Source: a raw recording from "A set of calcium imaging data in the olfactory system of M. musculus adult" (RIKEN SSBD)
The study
Two-photon GCaMP imaging of sensory neuron cell bodies, their axon terminals in glomeruli, and mitral/tufted cells, comparing activity during nasal airflow (natural breathing, artificial sniffing or continuous flow) and during odors at several dilutions.

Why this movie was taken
It is one of a series of odor trials; this file was not picked for what it shows. A living, tracheotomized mouse is imaged in the olfactory bulb; GCaMP3 is in mitral/tufted cells (dendrites in glomeruli, inferred). Odor: acetophenone 1:100 (inferred from the label) for 12 s, with artificial sniffing about every 0.6 s (inferred). Stimulus times were not recorded; onset near 55 s is inferred from other sampled trials, so offset would be near 67 s. Both panels show the same 366 x 24 µm strip, about 0.66 µm per displayed pixel. Top: fluorescence (gray). Bottom: dF/F against the mean of 48-53 s, blurred: black no change, red +30%, yellow +80%, white +150% or more, blue -25%, cyan -50%. 276 frames, 0.101 s apart, each the mean of 3 scans, cover 48.0-75.8 s of an 81 s recording. No motion or bleaching correction, so movement or drift can appear as dF/F change.

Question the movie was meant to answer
Does mitral/tufted fluorescence change around the odor period or with the sniff cycle, and if so where, when and in which direction?

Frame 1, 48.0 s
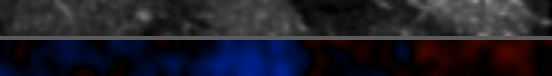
Mitral and tufted cells are the output neurons of the olfactory bulb. Each typically sends an apical dendrite into one glomerulus, where it branches into a tuft and receives glutamate from sensory axons that share one odorant receptor. Periglomerular and short-axon cells shape that input, so an odor can excite one glomerulus's output cells and suppress another's. GCaMP3 brightens as calcium enters these dendrites during depolarization and spiking, and decays over hundreds of milliseconds, which blunts 0.6 s sniff rhythms. Airflow alone can also drive sensory neurons, which are mechanosensitive as well as odor-sensitive, so the trial asks what acetophenone adds to, or removes from, sniff-driven activity.

The cells are now in their pre-odor state, about 7 s before the inferred onset. Textured neuropil probably marks dendritic tufts of at least two or three glomeruli, brightest in the one at the far right; the darker gap beside it holds little labelled dendrite, perhaps a vessel or unlabelled tissue. Calcium is not uniform even at rest: the central glomerulus sits about 10% below its own baseline mean, while the right one is slightly above. That suggests glomerulus-specific ongoing fluctuation, perhaps a sniff-cycle trough, though one frame cannot separate this from noise or a small focus shift.

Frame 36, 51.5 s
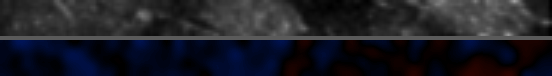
The right glomerulus's output cells already follow the artificial sniff before any odor, while the central glomerulus fluctuates on a slower schedule of its own. The right tuft crests 4-12% above baseline at about 48.6, 49.2, 49.8, 50.4 and 51.0 s and dips 5-10% below it in between, a steady 0.6 s interval. Nasal airflow by itself drives sensory axons in about half of glomeruli in other work (reviewed in PMC13116878), so each inhalation probably delivers a small sensory volley here, and GCaMP3 is fast enough to show it. The left dendrites swing by only 1-3%, so airflow drives them weakly at most.

The central tuft stays 10-12% below baseline until 48.5 s, rises to 14% above at 49.3 s, falls to 6% below by 49.8 s, then sits 4-7% above for most of 50.5-51.0 s. These swings last about a second and do not repeat at the sniff interval, so the earlier sniff-trough idea is weakened: spontaneous, tuft-wide bursts are more likely. Each swing fills one glomerulus while its fine processes stay in place, which points to shared calcium entry across sister mitral/tufted cells more than to movement. An odor effect must outlast or exceed both kinds of fluctuation.

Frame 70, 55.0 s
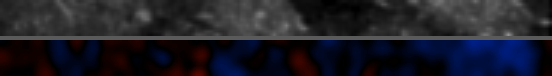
The central glomerulus's output cells fired what looks like a spontaneous burst, then returned to rest as the inferred odor onset arrived. Their tuft was about 9% below baseline at 53.4 s, rose to about 20% above it across most of its width by 53.7-53.9 s, more at its core, and was back at baseline by 54.2 s. A smaller bump of about 10% followed at 54.4 s and faded by 54.9 s. Rise and loss within about 0.4 s each fit a brief volley of calcium entry and quick clearance. Fine processes brightened in place and neighbouring glomeruli did not join, which argues against movement.

Sister mitral/tufted cells share sensory input and can excite one another within a glomerulus, so one larger airflow-driven input or a local burst could recruit them together. Odor is less likely, because the burst began early and faded, though onset is only inferred.

The right tuft keeps its 0.6 s rhythm, cresting up to 8% above baseline and falling to about 10% below between crests, and reaches 55.0 s in a trough. Its low value there is therefore probably the sniff phase, not inhibition or an effect of acetophenone.

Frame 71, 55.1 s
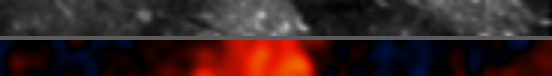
The central glomerulus's mitral/tufted cells take in calcium almost together: within 0.1 s their tuft goes from near baseline to about 30% above it, with patches above 40%, exceeding the 53.8 s burst. Its fine processes brighten in place and the rise stops at the border with the dark gap, so calcium entry is more likely than movement. Such an abrupt, tuft-wide rise fits a synchronous sensory volley, probably amplified by glutamate-mediated excitation among sister cells.

The right tuft returns from about 8% below baseline to near it, just when its 0.6 s sniff rhythm would bring it up, so this step needs no odor. The left neuropil shows no comparable rise.

The timing matches inferred odor onset, and the central jump is half as large again as the biggest pre-odor burst and faster, although one rise cannot by itself separate acetophenone from another spontaneous burst or a strong sniff response. The central tuft did not follow each sniff beforehand, so an ordinary airflow response is the weaker explanation.

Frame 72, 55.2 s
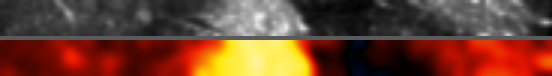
The central glomerulus's mitral/tufted cells are now driven well beyond anything seen before the odor: within 0.1 s their tuft climbs from about 30-45% to roughly 80-110% above baseline, two to three times the earlier swings. Calcium entry is still outrunning clearance, so these cells are probably firing a dense, synchronous volley. Acetophenone arriving on an inhalation becomes the likelier cause, although an unusually strong sniff remains possible until later cycles are seen.

The right glomerulus joins one frame later, from near baseline to about 25-35% above it, and the left neuropil rises more weakly and patchily. A strongly driven glomerulus would be expected to cross threshold sooner than weakly driven ones, which could explain this order; scattered light from the bright tuft may add to its nearest neighbours. The sparsely labelled gap stays near baseline and fine processes hold position, so neither a global brightness change nor movement accounts for the rise. No glomerulus shows suppression yet.

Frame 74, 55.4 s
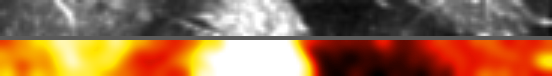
The mitral/tufted response is spreading into a second strong site: the left neuropil's output dendrites, only weakly active at 55.2 s, reach about 35-70% above baseline at 55.3 s and 60-110% by 55.4 s. The rise is greatest along an oblique process, probably a dendrite, and beside it, with both holding position. The strip nearer the central glomerulus rises less, so scattered light from that tuft cannot explain the left response; these cells are probably receiving their own sensory volley about 0.1-0.2 s later.

The central tuft passes 150% above baseline, where the display saturates and hides its peak. The right glomerulus levels off near 35-40% at 55.3 s, the moment its pre-odor sniff rhythm would crest, so it is probably giving an enlarged version of its usual sniff volley. Since the left started later yet overtook the right, drive strength alone no longer explains the order I proposed; each glomerulus's preferred sniff phase, receptor sensitivity, odor access or inhibition could also set latency. Such recruitment further favors acetophenone, though only about 0.3 s has passed since the rise began.

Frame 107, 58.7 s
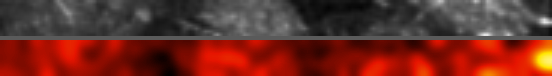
Each excited site rides on the sniff, but the strongest mitral/tufted response is transient. The central tuft stays at or above 150% until 56.7 s, then falls to about 105% at 57.6 s, 50% at 58.1-58.3 s and 22% at 58.7 s. Its fall pauses near 57.0, 57.6 and 58.2 s, one sniff apart, so its volleys are shrinking and calcium is not merely decaying after a single stop. Outlasting several sniffs strengthens the acetophenone interpretation. In other mice, glutamate input to mitral/tufted tufts often becomes strongly adapting at high odor concentrations (PMC8059884), so sensory adaptation is a good candidate; presynaptic or periglomerular inhibition could add to it.

The right glomerulus instead pulses from its first odor sniff: crests of about 43-53% at 55.9, 56.5, 57.1, 57.7 and 58.3 s, with troughs of 20-24% between. The left dendrites give two volleys near 100% at 55.5 and 56.1 s, almost none at 56.7 s, then crests of 37-46%, so they weaken too. Sparse processes beside the gap climb more slowly to about 30% by 57 s, and a small process at the far-right edge reaches 90-100%, both keeping a sniff-rate ripple. No glomerulus shows clear suppression.

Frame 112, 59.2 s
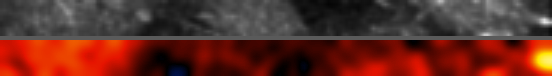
The left glomerular region's output cells fire again while the central glomerulus keeps losing its response. The left dendrites climb from about 20% above baseline at 58.8 s to about 40%, more along the oblique process, by 59.0-59.1 s, then begin to fall. The right tuft crests sooner, at roughly 40% at 58.8-58.9 s, and fades to about 20% by 59.2 s. This brief, staggered rise with processes in place fits one inhalation delivering a fresh sensory volley, with the right leading the left by about 0.2 s as it did near onset.

The central tuft pauses in its decline for about 0.2 s at 58.7-58.9 s, near 22%, then drops to about 8%. That small pause, timed with the right-side volley, suggests a last weak sniff-driven input, although scattered light could contribute. Weakening delivery to the whole nose is a less likely explanation for its decline; adaptation of its own sensory neurons, presynaptic inhibition of their terminals or local periglomerular inhibition probably holds it down. Suppression is not established, since the tuft is only returning to baseline.

The far-right process rises to about 105% and eases to 86%, in step with the right tuft.

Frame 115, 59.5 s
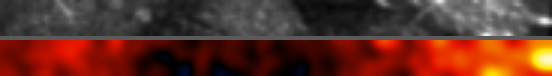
The right glomerulus's output cells fire again, 0.6 s after their 58.9 s crest, which matches the inferred sniff interval. Their tuft climbs from roughly 20% above baseline at 59.2 s to about 33% at 59.3 s and 44% by 59.4 s, then levels off. A bright structure at its border reaches about 80%. Processes brighten in place, so a fresh sensory volley is more likely than movement. The crest equals the last one but is a little below the 53% reached at 57.1 s, so this glomerulus has adapted only slightly.

The left dendrites meanwhile decay to 20-30%. Last cycle they peaked about 0.2 s after the right, so their next volley may still be coming; the two sites probably follow the same sniff at different phases.

The central tuft sinks to near baseline with hardly a pause as the right fires, consistent with local adaptation or inhibition. Its small negative patches are too shifting to call suppression. The far-right process climbs from about 85% to 105% with the right tuft, so it too receives the sniff-timed input.

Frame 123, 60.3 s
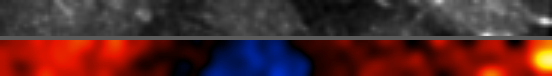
The central glomerulus's mitral/tufted cells pass from recovery into possible suppression. Their tuft drops below its pre-odor mean at about 59.7 s and reaches about 11% below by 60.3 s. So far this is no deeper or longer than the low state at 48.0-48.5 s, so it could still be an ordinary lull; what differs is that it follows a strong response. It fills the tuft and stops at the gap while neighbours stay excited, so a whole-field focus shift is unlikely. Ongoing firing may be removed by periglomerular or presynaptic inhibition, sensory adaptation or afterhyperpolarization.

The right tuft falls to about 20% above baseline at 59.8 s and peaks again at 43% at 60.0 s, 0.6 s after its last peak, strengthening sniff locking. The left dendrites reach about 30%, more along the oblique process, at 60.2 s, again about 0.2 s later. Around 59.6 s they only held near 20-25%, so the volley I expected was weak or absent: their sniff responses vary more. The far-right process dips to 86% and returns to 103% with the right tuft.

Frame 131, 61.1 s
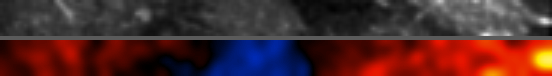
The central glomerulus's mitral/tufted cells are now held below their pre-odor range: their tuft settles about 14-15% under its pre-odor mean by 60.5-61.0 s, deeper than the 12% low before odor. The dip has lasted about 1.4 s, and the tuft barely moves when its right neighbour fires. Continuing loss of excitatory drive or sustained glomerular inhibition therefore fits better than a brief afterhyperpolarization, though local focus drift is not excluded.

The right glomerulus's output cells fire at about 60.6 s, reaching roughly 36%, fall to about 12% by 61.0 s, and rise again to 30% at 61.1 s. Two more cycles near the 0.6 s sniff interval strengthen sniff locking; calcium clears mostly between volleys, so GCaMP3 blunts this rhythm less than I expected.

The left dendrites mostly decay from about 28% to 13%. A weak rise to 24%, clearest along the oblique process near 60.7-60.8 s, suggests a small volley at the usual lag. The far-right process stays high but ripples, from about 80% in troughs to 90-95%, in step with the right tuft.

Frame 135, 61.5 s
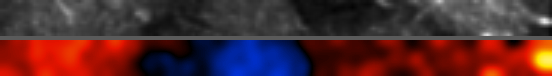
The left and right glomeruli's output cells fire in turn within one sniff, while the central glomerulus sits out again. The right tuft peaks at 61.2-61.3 s, about 43% above baseline and 0.6 s after its last volley, then drops to 19% by 61.5 s. The left dendrites rise from about 13% to 28%, more along the oblique process, as the right falls, a lag of about 0.2 s. Opposite changes with processes in place argue against whole-field movement.

The left's clearer volleys (about 59.1, 60.2 and 61.5 s) fall roughly every second sniff, with weak ones between. Lingering inhibition or incomplete sensory recovery might cause this alternation, though three volleys are few.

The central tuft stays about 12-16% below baseline, so suppression now exceeds 1.5 s. The right tuft's loss of over half its signal in about 0.2 s suggests that the central tuft's slower decline after 57 s included waning firing, not only indicator decay, although large calcium loads can clear more slowly.

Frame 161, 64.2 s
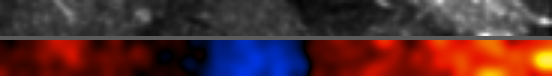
The central glomerulus's mitral/tufted cells stay silenced while both neighbours keep following the sniff. Their tuft deepens from about 16% to 19% below its pre-odor mean, clearly under the 12% low seen before odor, and suppression now exceeds 4 s. It varies by only about 1-2%, where pre-odor swings spanned over 20%, so its ongoing bursts have probably stopped. Three other trials of this strip show the tuft falling to almost the same floor after starting bright again, which makes progressive focus drift an unlikely cause. In comparable work, suppressed calcium in mitral/tufted tufts nearly always came with reduced glutamate input (PMC8059884), so lost or adapted sensory drive, or inhibition of glutamate release, is a stronger candidate than direct inhibition of the dendrites.

The right tuft crests at 38-45% every 0.6 s and falls to 14-22% between, with little sign of adaptation. The left dendrites fire on every sniff here, with crests near 62.0, 62.6, 63.2 and 63.8 s of 36, 34, 41 and 26%, each about 0.15-0.2 s after the right. Volley strength varies, but true skipping is unlikely. The far-right process ripples in time with the right tuft, from about 75% to 98%.

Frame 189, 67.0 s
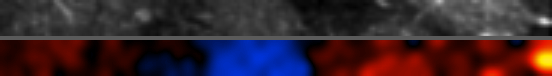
The right glomerulus's output cells keep firing on every sniff until the inferred offset, and the drive may only now be starting to fail. Their tuft crests at 43-46% near 64.8, 65.4, 66.0 and 66.6 s, with troughs of 13-18%, so it shows little adaptation late in the odor. By 67.0 s it is at about 11%, only slightly under earlier troughs, so a missing next volley is needed to show offset.

The left dendrites do weaken: their crests fall to 17-22% near 65.0 and 65.6 s and about 12% at 66.1 and 66.6 s, still just after each right crest. Adaptation or growing inhibition could cause this. Sparse processes beside the gap also cycle, between about 12% and 22%, but crest about 0.2 s before the right tuft, so they probably belong to another glomerulus with its own sniff phase.

The central tuft remains 16-19% below baseline, extending suppression past 7 s without rebound yet. The far-right process rises and falls with the right tuft, from about 70% to 94%, so both probably receive the same sniff-timed odor drive.

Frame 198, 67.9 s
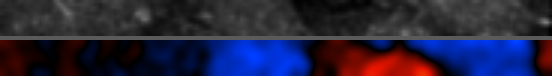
The right glomerulus's output cells lose their odor drive: their tuft passes through the expected 0.6 s sniff interval without a clear volley, slides below baseline by 67.4 s and reaches about 17% below by 67.9 s. That missing volley supports odor offset. The undershoot suggests resting airflow-driven firing has also stopped, perhaps through lingering inhibition, sensory fatigue or afterhyperpolarization. The far-right process falls from about 70% to 11%, so its long activity was probably odor-dependent. The left dendrites fade to near baseline.

Beside the gap, sparse processes do the opposite: they crest at 67.1 s and again at 67.7 s, one sniff apart, the second reaching about 28% on average and over 40% at its core, their largest since about 57.5 s. The airflow rhythm therefore continues after the odor drive fails. These processes may belong to another glomerulus released from lateral inhibition as its neighbour falls silent, an off-type response; smaller rises at the same time in three other trials make chance or a focus shift unlikely.

The central tuft remains about 20% below baseline, so its suppression has not yet ended with the odor.

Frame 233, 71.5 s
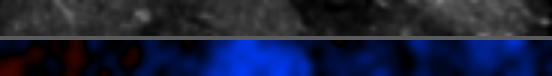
The output cells enter an after-odor state in which the excited sites fall quiet, but inhibition or lost drive persists in the tufts. Sparse processes beside the gap lose most of their rise by 68.5 s, give a last small crest of about 10% at 68.8 s, and reach baseline by 69.6 s. This fits a brief run of shrinking, sniff-timed volleys. The right tuft was still about 17-20% below baseline then, so sustained release from its inhibition, my 67.9 s idea, now looks less likely than a brief rebound or late odor input.

The right tuft holds near 20% below baseline until 68.8 s, then recovers gradually to about 9-13% below by 71.5 s. A ripple of a few percent returns on the way, with crests at about 69.0, 69.6, 70.2, 70.8 and 71.3 s, so airflow-driven volleys are coming back at the sniff rate as fatigue or inhibition lifts.

The central tuft reaches its lowest level, about 22-23% below, near 69.4 s and remains about 20% below at 71.5 s, over 4 s past inferred offset, with no such ripple. Ongoing odor is therefore probably not needed to hold it down. The left dendrites and far-right process stay near baseline, arguing against general bleaching.

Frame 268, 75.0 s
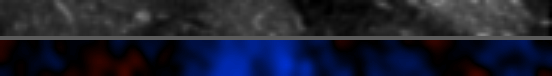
The output cells are slowly leaving their after-odor low state, the right glomerulus ahead of the central one. The right tuft pulses again on each sniff while its mean climbs: crests rise from about 13% below baseline at 71.9 s to 7% below at 72.5 s and 2% below at 75.0 s, and the troughs between them from about 19% to 10% below. Lingering inhibition or sensory fatigue is probably fading there, letting airflow-driven firing return.

The central tuft holds at about 20% below baseline until 74.2 s, then eases to 13-14% below by 75.0 s, some 8 s past inferred offset. Its stronger odor response may have left deeper sensory adaptation or longer-lasting glomerular inhibition. This late easing is strongest along a curved process that was also bright in the pre-odor burst. The same process brightens late, at 73.5-75 s, in three other trials of this strip, so returning calcium, perhaps in one dendrite before its neighbours, is more likely than a chance focus shift.

The left dendrites and far-right process stay near baseline.

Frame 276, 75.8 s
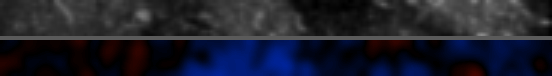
The right glomerulus's output cells are cycling with airflow again, and the central glomerulus's are partly recovering. The right tuft sits about 3% below baseline at 75.0 s, drops to about 11% below at 75.3-75.4 s, and is back at baseline at 75.6 s, about 0.6 s after its previous crest. Calcium clearing between two weak sniff-driven volleys fits this, since it continues the rhythm of the preceding seconds, with swings now about as large as before odor.

The central tuft climbs from about 13% below baseline to 5% below at 75.5 s, its highest level since suppression set in, then slips back to 11% below by 75.8 s. The curved process leads this rise and other parts of the tuft join. A slow, uneven swing of this kind resembles the tuft's pre-odor fluctuations, so its ongoing bursts may be starting to return about 8 s past inferred offset as sensory adaptation or glomerular inhibition lifts. The recovery is incomplete when the record ends. The left dendrites stay near baseline.

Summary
Mitral/tufted cells carry olfactory-bulb output, and their dendritic tufts sum sensory drive and local inhibition within single glomeruli. Before odor (48-55 s), the right tuft already rippled by 5-10% at the 0.6 s sniff rate, while the central tuft showed slower bursts of up to about 20%. From 55.1 s the central tuft brightened abruptly and passed 150% above baseline by 55.4 s; the right tuft and left dendrites joined within about 0.3 s, and sparse processes beside the gap followed more slowly. The central response lasted about two seconds, collapsed by 59 s, then fell to 11% below baseline by 60.3 s and 16-22% below from about 62 s. Its neighbours stayed excited: the right tuft pulsed on every sniff, while the left dendrites gave volleys of varying, waning strength about 0.15-0.2 s later. After 66.6 s the right tuft missed a volley and dipped to 20% below baseline, the far-right process fell to near zero, and the sparse processes rose briefly. The right tuft regained its sniff ripple from about 69 s and neared baseline by 75.6 s; the central tuft began to recover only after 74 s. Adaptation and glomerular inhibition probably shaped these differences, but neither was measured.

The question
Yes, fluorescence changes both around the inferred odor period and with the sniff, in site-specific directions. The central tuft rises (55.1 s), then falls below baseline (60-75 s), while the left dendrites, right tuft, sparse processes and far-right process stay raised until about 67 s. Sniff-rate modulation is clear in the right tuft before, during and after odor, and during odor also in the left dendrites, far-right process and sparse processes. Three other acetophenone trials of the same strip repeat the onset, the central dip to almost the same floor, and the right undershoot and recovery, so drift is an unlikely cause. Without stimulus or sniff records or a blank trial, neither acetophenone nor sniff phase is proven as the cause.

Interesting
1. The central tuft's low state outlasts the inferred odor by about 7 s and lies below its lowest pre-odor level. Ongoing activity has probably stopped; calcium cannot show hyperpolarization. In comparable work such suppression usually came with reduced glutamate input (PMC8059884). The low signal is fairly certain, its cause is not. Imaging sensory terminals in the same glomerulus, with and without GABA-B blockade, would separate lost input from inhibition.

2. The right tuft leads the left dendrites by about 0.15-0.2 s and trails the sparse processes by a similar time, although the central tuft led at onset. Glomeruli may prefer different sniff phases. Confidence is fairly high for the lags, lower for the cause. Faster imaging with recorded airflow and varied sniff rates would test it.

3. As the right tuft loses its drive, the sparse processes beside it give larger volleys at 67.1 and 67.7 s, still on the sniff rhythm. Release from lateral inhibition could cause this off-type response, as could a different sensitivity to falling odor. Confidence is moderate, since three other trials show smaller versions. Silencing the right glomerulus's output during odor would test it.

